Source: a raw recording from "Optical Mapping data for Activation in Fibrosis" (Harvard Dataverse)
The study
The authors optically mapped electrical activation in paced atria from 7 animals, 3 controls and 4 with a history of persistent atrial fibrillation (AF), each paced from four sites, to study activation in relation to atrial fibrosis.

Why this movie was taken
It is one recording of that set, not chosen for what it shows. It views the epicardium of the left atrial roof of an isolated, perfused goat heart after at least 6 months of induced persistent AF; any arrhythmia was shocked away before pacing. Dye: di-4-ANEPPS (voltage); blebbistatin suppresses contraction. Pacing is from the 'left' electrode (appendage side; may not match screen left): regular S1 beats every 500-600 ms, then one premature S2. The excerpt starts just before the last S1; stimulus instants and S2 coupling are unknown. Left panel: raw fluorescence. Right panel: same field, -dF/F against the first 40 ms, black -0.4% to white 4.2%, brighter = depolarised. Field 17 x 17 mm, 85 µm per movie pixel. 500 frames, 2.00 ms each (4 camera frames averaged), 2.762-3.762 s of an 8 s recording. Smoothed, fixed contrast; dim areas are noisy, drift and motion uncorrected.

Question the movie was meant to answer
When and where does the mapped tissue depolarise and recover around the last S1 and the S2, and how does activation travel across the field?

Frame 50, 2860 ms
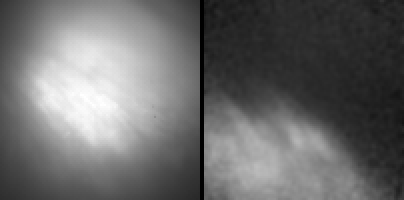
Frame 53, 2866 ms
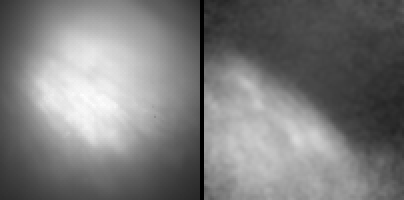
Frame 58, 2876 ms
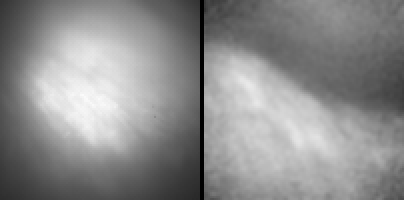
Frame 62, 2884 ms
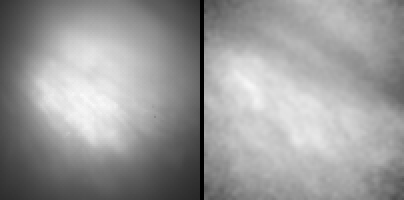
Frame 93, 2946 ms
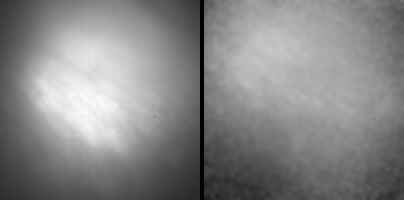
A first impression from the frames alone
Two-stage upstroke: a slow, even rise to about 40% before the steep phase. Seen: the strip climbs evenly over about 20 ms, without an edge, to roughly 40% of its final signal on the S1 and near half on the S2, and only then shows a steep upstroke. The foot is no stronger beside the bright flank than several millimetres away. Known: optical signals sum cells through depth, and scattered light fades with distance. Inference: a deeper layer may be activated early beneath an epicardium that fires later, which would be layer dissociation during simple pacing rather than during AF. Electrotonic current across the line and scatter remain possible contributors.

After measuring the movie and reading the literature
Two-step activation of a late atrial strip
In one paced goat atrium with a history of atrial fibrillation, a strip of tissue lights up in two steps about 17 ms apart on both beats seen, which may mean that hidden muscle fires early beneath it, although strong blurring of light over that part of the field is not excluded.

The depth claim lacks the test it needs. There is no endocardial recording or second wavelength, a texture test for depth was null, and one form of light scatter is not excluded.

What is seen is firm. On 2 of 2 beats of this one movie, the strip beyond the slow line depolarises in two stages. The first starts at about 92-94 ms, rises steadily for about 20 ms to 40-50% of the final signal, and gives way to a steeper phase about 17 ms later. The unprocessed panel shows the same curve, and S1 and S2 are nearly equal. At 100 ms the foot is 0.15-0.18 of final signal from 1 to 8 mm beyond the flank, although it later grows towards the far side. Two clean peaks are resolved in 284 and 265 of 2500 sampled pixels, 97 of them on both beats; elsewhere in the strip it is a ramp with a kink.

The cause is not settled. A single blur across the field fails: with all strip sources late it gives at most 0.14 of amplitude at 104 ms against 0.24 seen, while synthetic scatter data are fitted well. Left free, the models place about a third of the strip's sources early. But if only the upper field is blurred, and sources outside the field are allowed, 80-90% of light in a 3 mm kernel gives 0.19-0.21. That blur is extreme beside a stage-two boundary about 2 mm wide, and still fits worse than two local steps, yet the upper field does look smooth. Electrotonic current cannot be equal over 8 mm, and a single slow upstroke misses the kink.

I judge two asynchronous groups of cells in or under the strip at about 60%, and an early deeper layer at about 40%. Interleaved strands would give the same light.

No comparable strip appears in 5 of 5 other movies. Small two-peaked patches occur in 2 of 3 other AF movies, repeating above chance only in G19004, and 0 of 2 controls show more than traces. This does not support a disease claim.

The matching paper (inferred) uses one activation time per pixel, and I found no discussion of upstroke shape. PMC9901579 already reads two-peaked upstrokes as separate activations of layers; PMC4400155 shows depth and scatter both shape upstrokes; PMC7074567 reports similar layer delays in human atria outside AF. What remains is a new instance in a paced left atrial roof.

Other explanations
1. Light spreading from the active tissue on both sides, with much stronger blur over the upper field (fat, thickness, curvature or defocus): about 30%, not excluded. For; the upper field lacks fine texture in the raw image; the far side activates early too. Against: it needs 80-90% of light spread over a kernel about 7 mm wide at half height, while the stage-2 boundary stays about 2 mm wide; the foot is still short by 0.03-0.05 at 104 ms. Wider kernels (4 mm) reach 0.20-0.23 but raise the strip error to 0.045-0.053 and the upper-field error to 0.06-0.08. 
A single blur for the whole field is rejected by; uniform glare fits badly and the strip is at 0.01 at 92 ms when the field mean is 0.06. 
2. Early and late strands side by side in one layer, or a tilted wave climbing through the wall: about 20%, part of the 60% above. One-sided imaging cannot separate this from stacked layers. 
3. Electrotonic foot: under 5% as main cause. Electrotonus fades over about a millimetre (established knowledge); the early foot is equal at 1 and 8 mm. 
4. One truly slow upstroke: about 5%; RMS 0.029 against 0.0137, and misses the kink. 
5. Motion, bleaching, smoothing, frame averaging, excerpting: under 3%. The foot is in the unprocessed panel, repeats 254 ms later and lasts 10 frames. Projection of depth and lateral light onto one pixel is a different matter: it is inherent and is rival 1.

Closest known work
Nearest: PMC9901579 (opened): sheep ventricle, di-4-ANEPPS; says upstroke shape depends on the order in which cell layers fire, and treats two derivative peaks with a 75% valley as two activations, citing Fedorov 2010. Same signal type and reading. Left as new: its occurrence along a late line in a paced goat left atrial roof after AF, on a regular and a premature beat. 
PMC4400155 (opened): rabbit ventricle, near-infrared dye; splits the optical upstroke into depth-weighted and lateral-scatter parts using microelectrodes. Same ambiguity, resolved there by recordings absent here. 
PMC7074567 (opened): human right atrium, paired electrodes; endo-epicardial delays of 10-15 ms or more outside AF, increased by extrasystoles. Similar delay, not optical. 
PMC13098657 (opened): human left atrial posterior wall; asynchrony in AF, block between layers also seen infrequently in sinus rhythm. 
PMC7047215, PMC6798176, PMC4164003: abstracts only, from searches; fibrosis model of dissociation, and effects of slowing and scatter on upstrokes.

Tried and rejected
Fixed-point scatter deconvolution was not a true least-squares fit; replaced by gradient fits. The first constrained fit (sources at 112 ms or later) was too lenient at 110 ms; tightened in a check. My earlier conclusion that scatter is too weak held only for one blur across the field; a check tested a blur confined to the upper field and weakened it. Unconstrained scatter with 80% of light in a 1.5-2 mm kernel fits (0.028-0.030) but places early sources in the strip. Plane-fit velocities had R2 0.06-0.17 and are not used. The depth texture test was null. The halo test in other movies shows wide halos ahead of fast fronts in controls too (0.30-0.35 at 3 mm), so a halo at a single instant is not specific. Long ramps (10-90% rise of 24 ms or more) are common in 3 of 4 AF movies and rare in controls, but slow conduction alone lengthens optical upstrokes, so they are not counted as repeats.

